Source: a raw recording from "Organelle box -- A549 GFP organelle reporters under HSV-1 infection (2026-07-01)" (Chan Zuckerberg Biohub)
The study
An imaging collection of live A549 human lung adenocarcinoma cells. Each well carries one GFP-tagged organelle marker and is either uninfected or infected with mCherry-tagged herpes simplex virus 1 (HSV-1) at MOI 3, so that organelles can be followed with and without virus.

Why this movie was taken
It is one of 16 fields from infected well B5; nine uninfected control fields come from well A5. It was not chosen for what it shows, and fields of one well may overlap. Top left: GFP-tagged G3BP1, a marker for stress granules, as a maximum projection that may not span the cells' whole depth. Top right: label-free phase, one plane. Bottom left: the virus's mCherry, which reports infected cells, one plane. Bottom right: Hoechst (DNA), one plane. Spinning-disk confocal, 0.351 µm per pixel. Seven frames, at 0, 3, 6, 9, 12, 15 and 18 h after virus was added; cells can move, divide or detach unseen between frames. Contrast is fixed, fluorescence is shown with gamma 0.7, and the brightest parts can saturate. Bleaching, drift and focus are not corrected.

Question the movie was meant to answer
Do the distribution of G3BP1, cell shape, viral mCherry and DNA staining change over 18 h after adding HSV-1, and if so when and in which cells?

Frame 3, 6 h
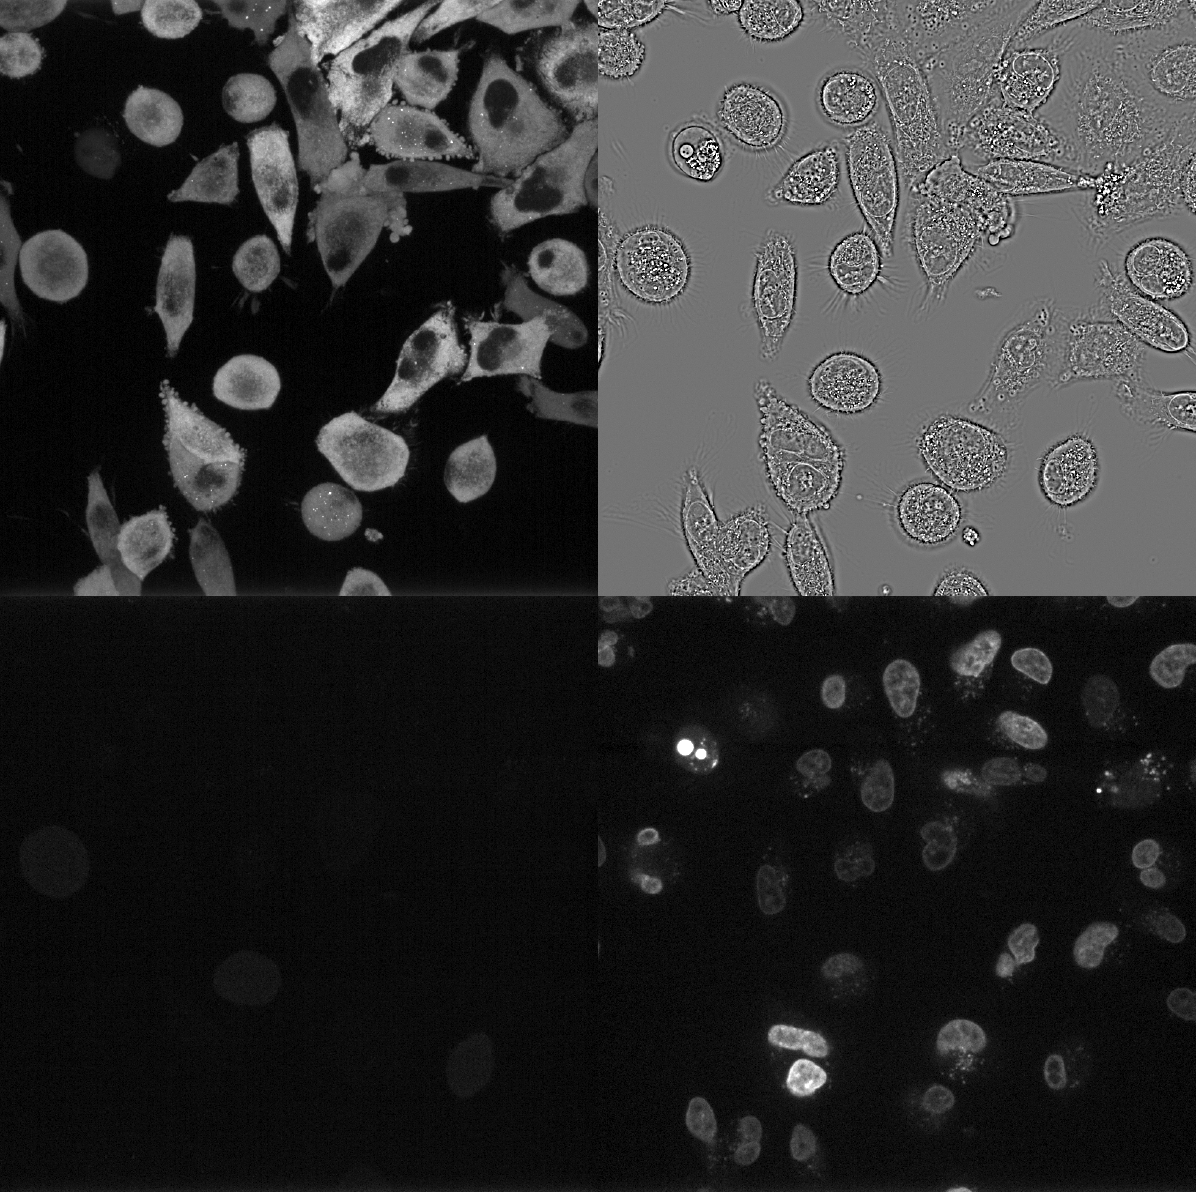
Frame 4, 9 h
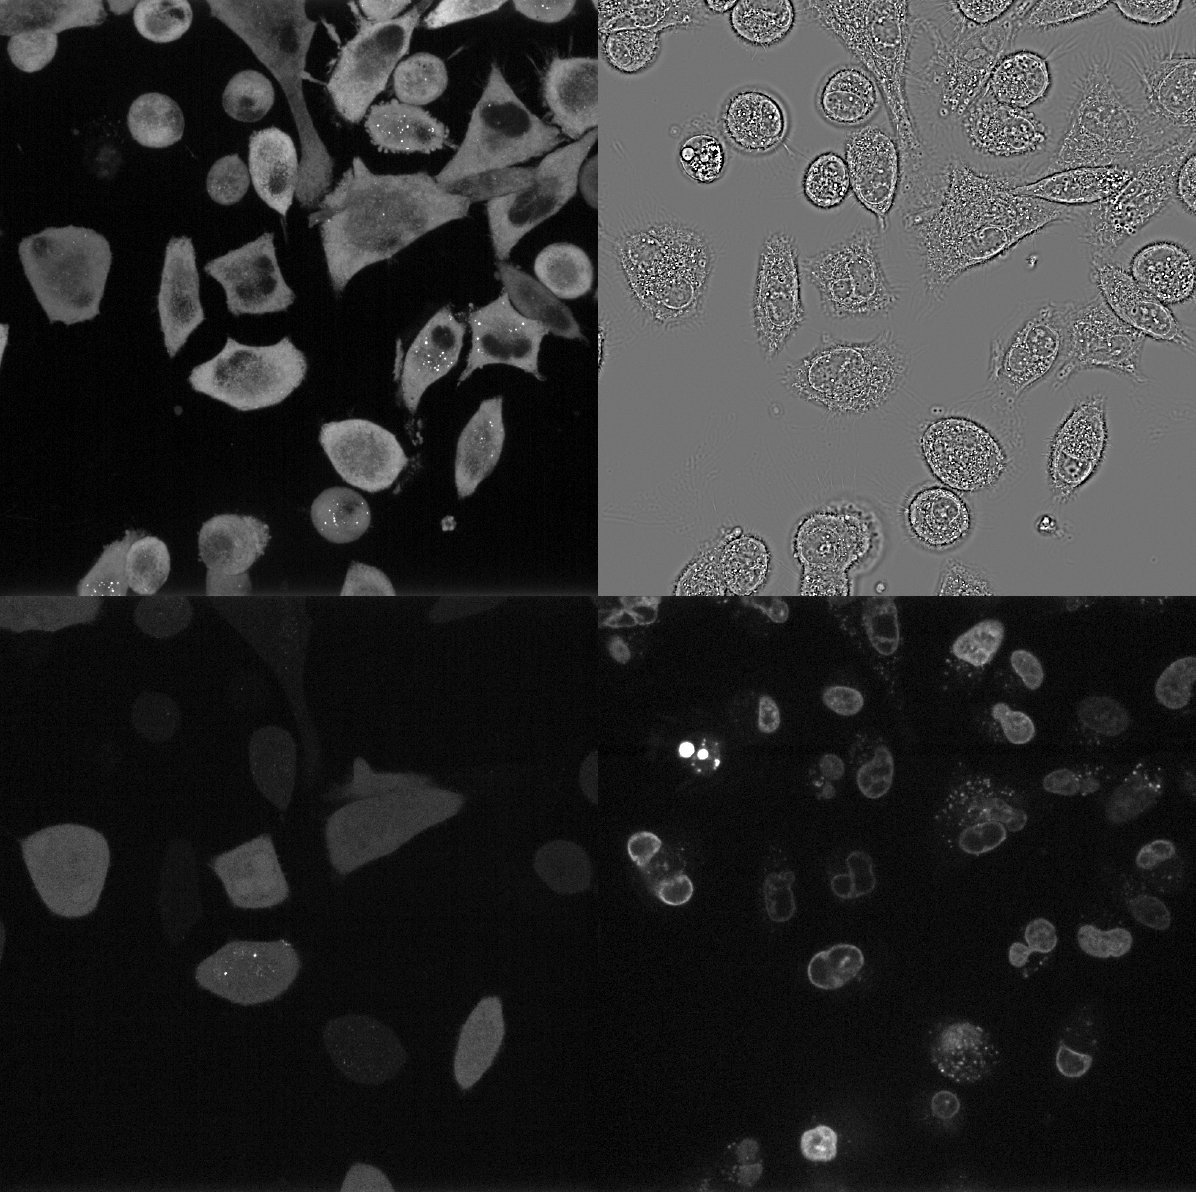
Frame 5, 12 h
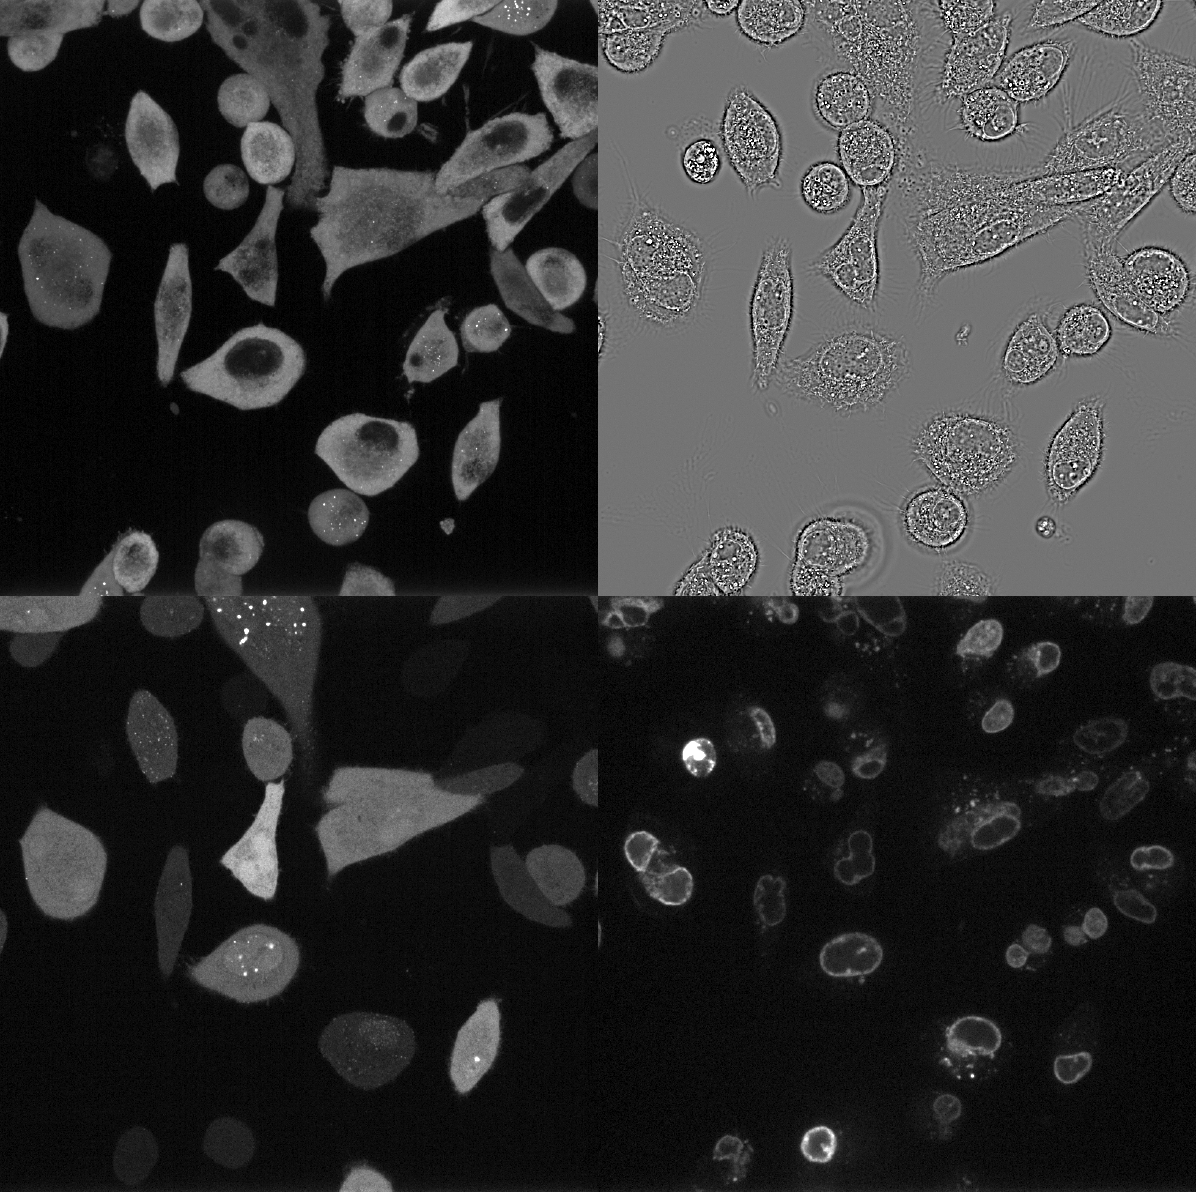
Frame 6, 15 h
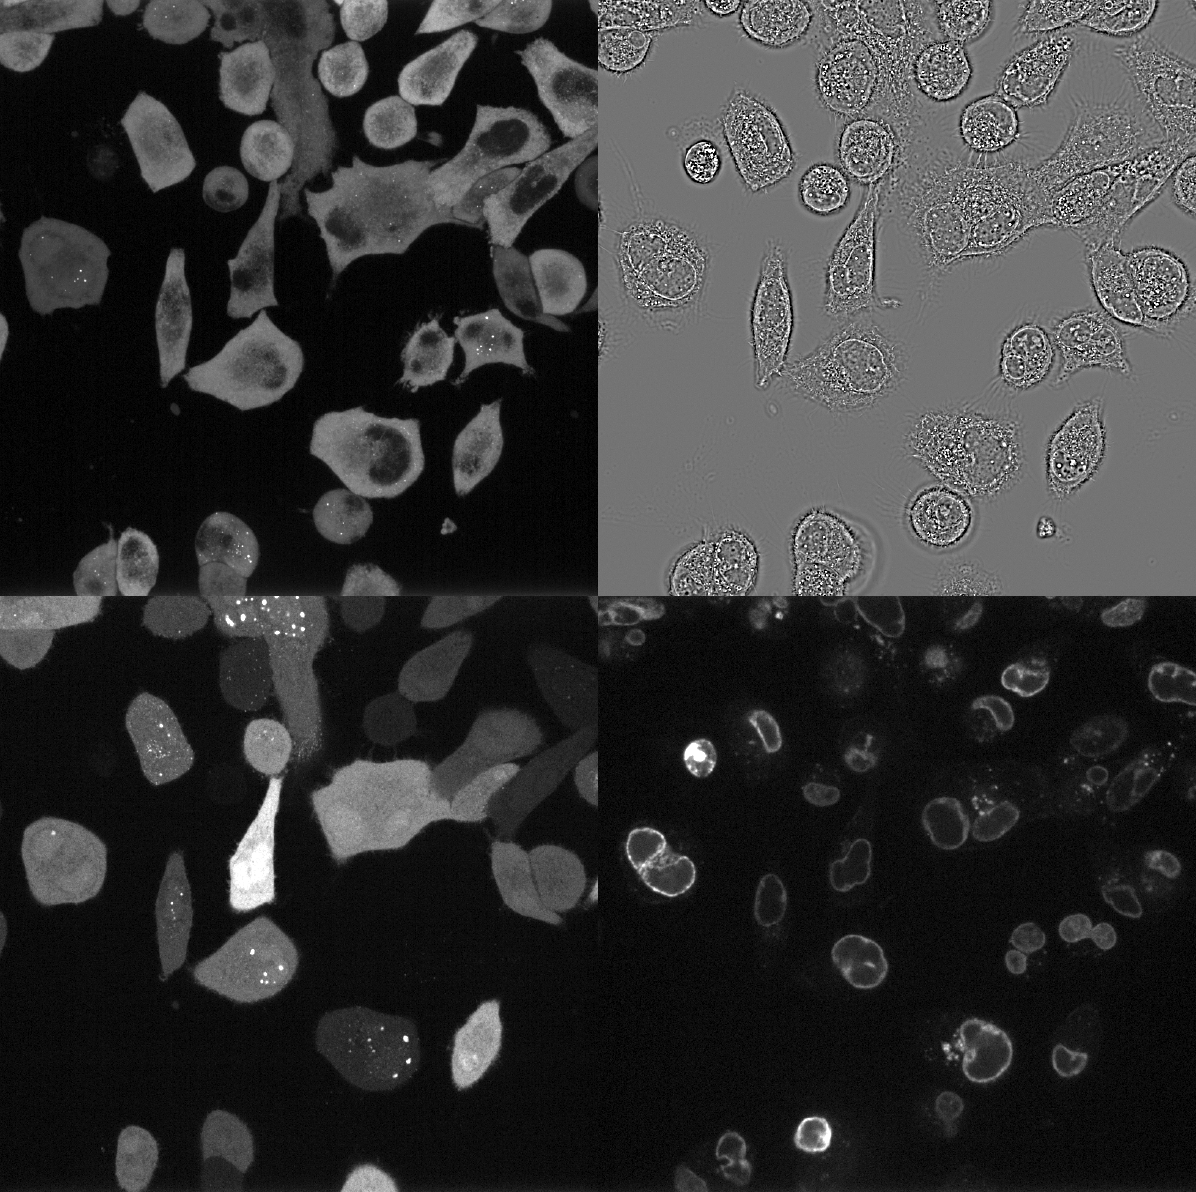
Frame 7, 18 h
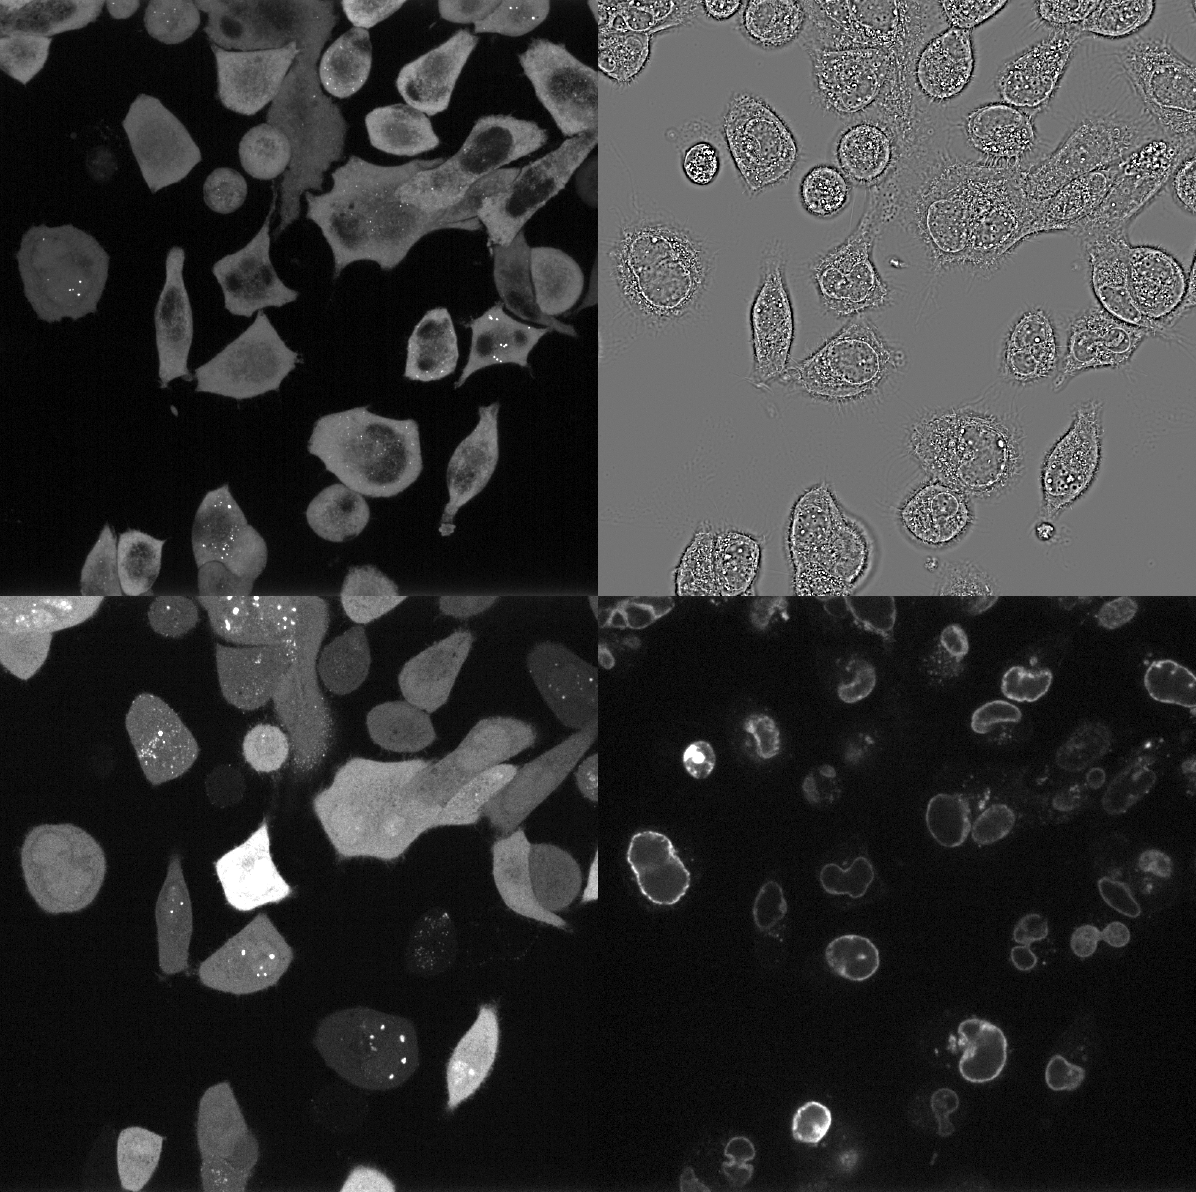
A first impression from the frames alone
MCherry puncta do not scale with total mCherry, suggesting two expression patterns. Frames: the large lower cell and the upper-left cell carry conspicuous puncta over weak or moderate diffuse signal. The triangular and left cells have stronger diffuse signal but few puncta, and the small central cell saturates, so puncta there could be hidden. One right-hand cell at 18 h has many puncta over very weak diffuse signal when it is first clearly positive. Known: the tagged viral protein is not given. Inference: simple concentration-driven aggregation would put most puncta in the brightest cells. Different infection stages, an assembly block, or free mCherry split from the fusion protein could explain the smooth bright cells.

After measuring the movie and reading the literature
Viral protein spots only loosely follow cell brightness
In herpes-infected lung cells, the red viral protein gathers into bright spots in some cells but not in others of similar brightness, although across many cells brighter ones do tend, weakly, to have more spots.

HSV-1 assembles capsids in the nucleus and finishes particles in the cytoplasm, so a tagged viral protein may be soluble, in particles or in aggregates. Does spot formation simply follow how much protein a cell has?

First, what went against the claim. Across four fields of one well, bright-spot number rises weakly with diffuse level at 18 h (rho 0.33, 140 objects). In 19 automatically tracked cells, the five persistently spotty ones were brighter at 18 h than the nine smooth ones, and only one of five level-matched pairs differed in spot state. The bright spindle cell gains spots as it brightens. So spots are not independent of level.

The reader's examples nevertheless mostly hold. The large lower cell has six bright spots at diffuse 81; the triangular cell has none through 399 and two at 420. The left and teardrop cells turn positive at 6 h with equal signal and level off near 290, with 0-1 and 5-7 spots. That pair was chosen by eye. Of 34 objects at 250-400, 21 have none and nine have three or more. One uninfected control has none.

Could the imaging do this? Partly. Pasted bright spots were recovered at least 57 times in 60 in the triangular and left cells, so noise and glare do not hide them there. But the central cell is too saturated at 15-18 h, and the dim right-hand cell's grains would be invisible in bright cells. mCherry is one plane, not a projection; the left cell's single nuclear spot at 15 h is gone at 18 h. Missed planes remain possible and need z-stacks, which these movies lack. Fixed gamma was inverted before measuring; 3 h gaps hide the order of events.

"Two expression patterns" is too simple. Counts are overdispersed, two classes are not shown, and the spots differ in place: nuclear bodies in the teardrop and large lower cells, mostly cytoplasmic grains in the upper-left cell.

The best explanation is a structural-protein fusion with a soluble pool and local accumulations, where level, stage and plane each contribute. This is inference: the fusion is not named, and cleavage to free mCherry, fusion-loss variants and an assembly block are untested.

The nearest paper opened is PMC3432071: VP26-fusion aggregates appear in a growing subset of nuclei. Heterogeneous HSV-1 expression is also known (PMC6570482), and assembly depends on a late-protein threshold (PMC12153267). What is left is a modest live per-cell comparison in A549 cells, from one well, of an already known kind of heterogeneity.

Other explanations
1. Infection stage or staggered onset: about 0.5 as a major contributor, 0.25 as the sole cause. For: spots appear and coarsen with time; 2 of 11 tracked cells with no spots at 12 h are spotty at 18 h, and 4 of the 5 persistently spotty tracks had at most 1 spot at 12 h. Against: left/teardrop pair in the same 3 h onset bin; triangular cell nearly spotless through 103-420. Onset of the tag does not fix later steps.
2. Single-plane sampling: about 0.25 for the main contrast. For: left cell has one nuclear spot (contrast 428) at 15 h, none at 12 or 18 h. Against: its nuclear rim is in focus at 9-18 h, and teardrop has 5-7 spots in three frames. Needs z-stacks, which are not available for mCherry.
3. Weak concentration dependence with scatter: about 0.5 as contributor; see the positive correlations. It does not explain six spots at diffuse 81 in the large lower cell.
4. Saturation or shot-noise masking: shown for central at 15-18 h and for the dim cell's grains; excluded for triangular and left.
5. Free mCherry split from the fusion, or stock variants without the fusion: about 0.1; no test possible in pixels.
6. Assembly block in smooth cells: about 0.1; no assembly readout.
7. Uptake of shed particles, for the dim dotted cell only: about 0.2; it also has diffuse signal and many specks lie over its nuclei.
8. Autofluorescence or G3BP1 bleed-through: under 0.03; control empty; mean GFP contrast at 23 mCherry spots in the dim cell is -12.

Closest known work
PMC3432071 (opened in part), nearest: fluorescent VP26 HSV-1. Nuclei scored none, single, grainy or aggregate; aggregates rise with time (25% of nuclei at 6 h, 70% at 10 h for the GFP strain) and depend on tag, cell type and progression; cytoplasmic capsid dots too. Same: mixed nuclear phenotypes, large bodies, cytoplasmic dots. Different: known tag, Vero cells, fixed. Left as new: only a live, per-cell comparison of spot number with diffuse level in A549 cells, with an unknown tag.
PMC12153267 (opened in part): Venus-Us11 sorting; progeny and nucleocapsid maturation need a late-protein threshold, above which yield correlates with level (r 0.87). No puncta count.
PMC6570482 (opened in part): ICP4-YFP HSV-1; extreme single-cell variation and several ICP4 localisations.
PMC12716837 (opened in part): eYFP-VP26 puncta and juxtanuclear assembly compartments at 16 h; says cells progress at different rates.
PMC5671993 (abstract only): onset differs by over 3 h between cells.
PMC8123221 (abstract only): ICP4 condensates are dose- and time-dependent.

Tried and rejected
First segmentation counted background as cells and gave inflated correlations (0.44 pooled at 18 h); repeated on mCherry-positive objects. First injection run returned nothing; rerun. The claim that spots do not scale with level at all was dropped: pooled rho 0.33 and tracked spotty cells brighter at 18 h. A general claim from matched pairs was dropped after 1 of 5 tracked pairs proved discordant; tracking kept only 19 cells, lost the teardrop and split the upper-left cell, so the test is weak both ways. Two discrete classes were not established; counts are only overdispersed. Control extracellular specks were unusable (0-7 thousand px free area from 15 h at the latest).

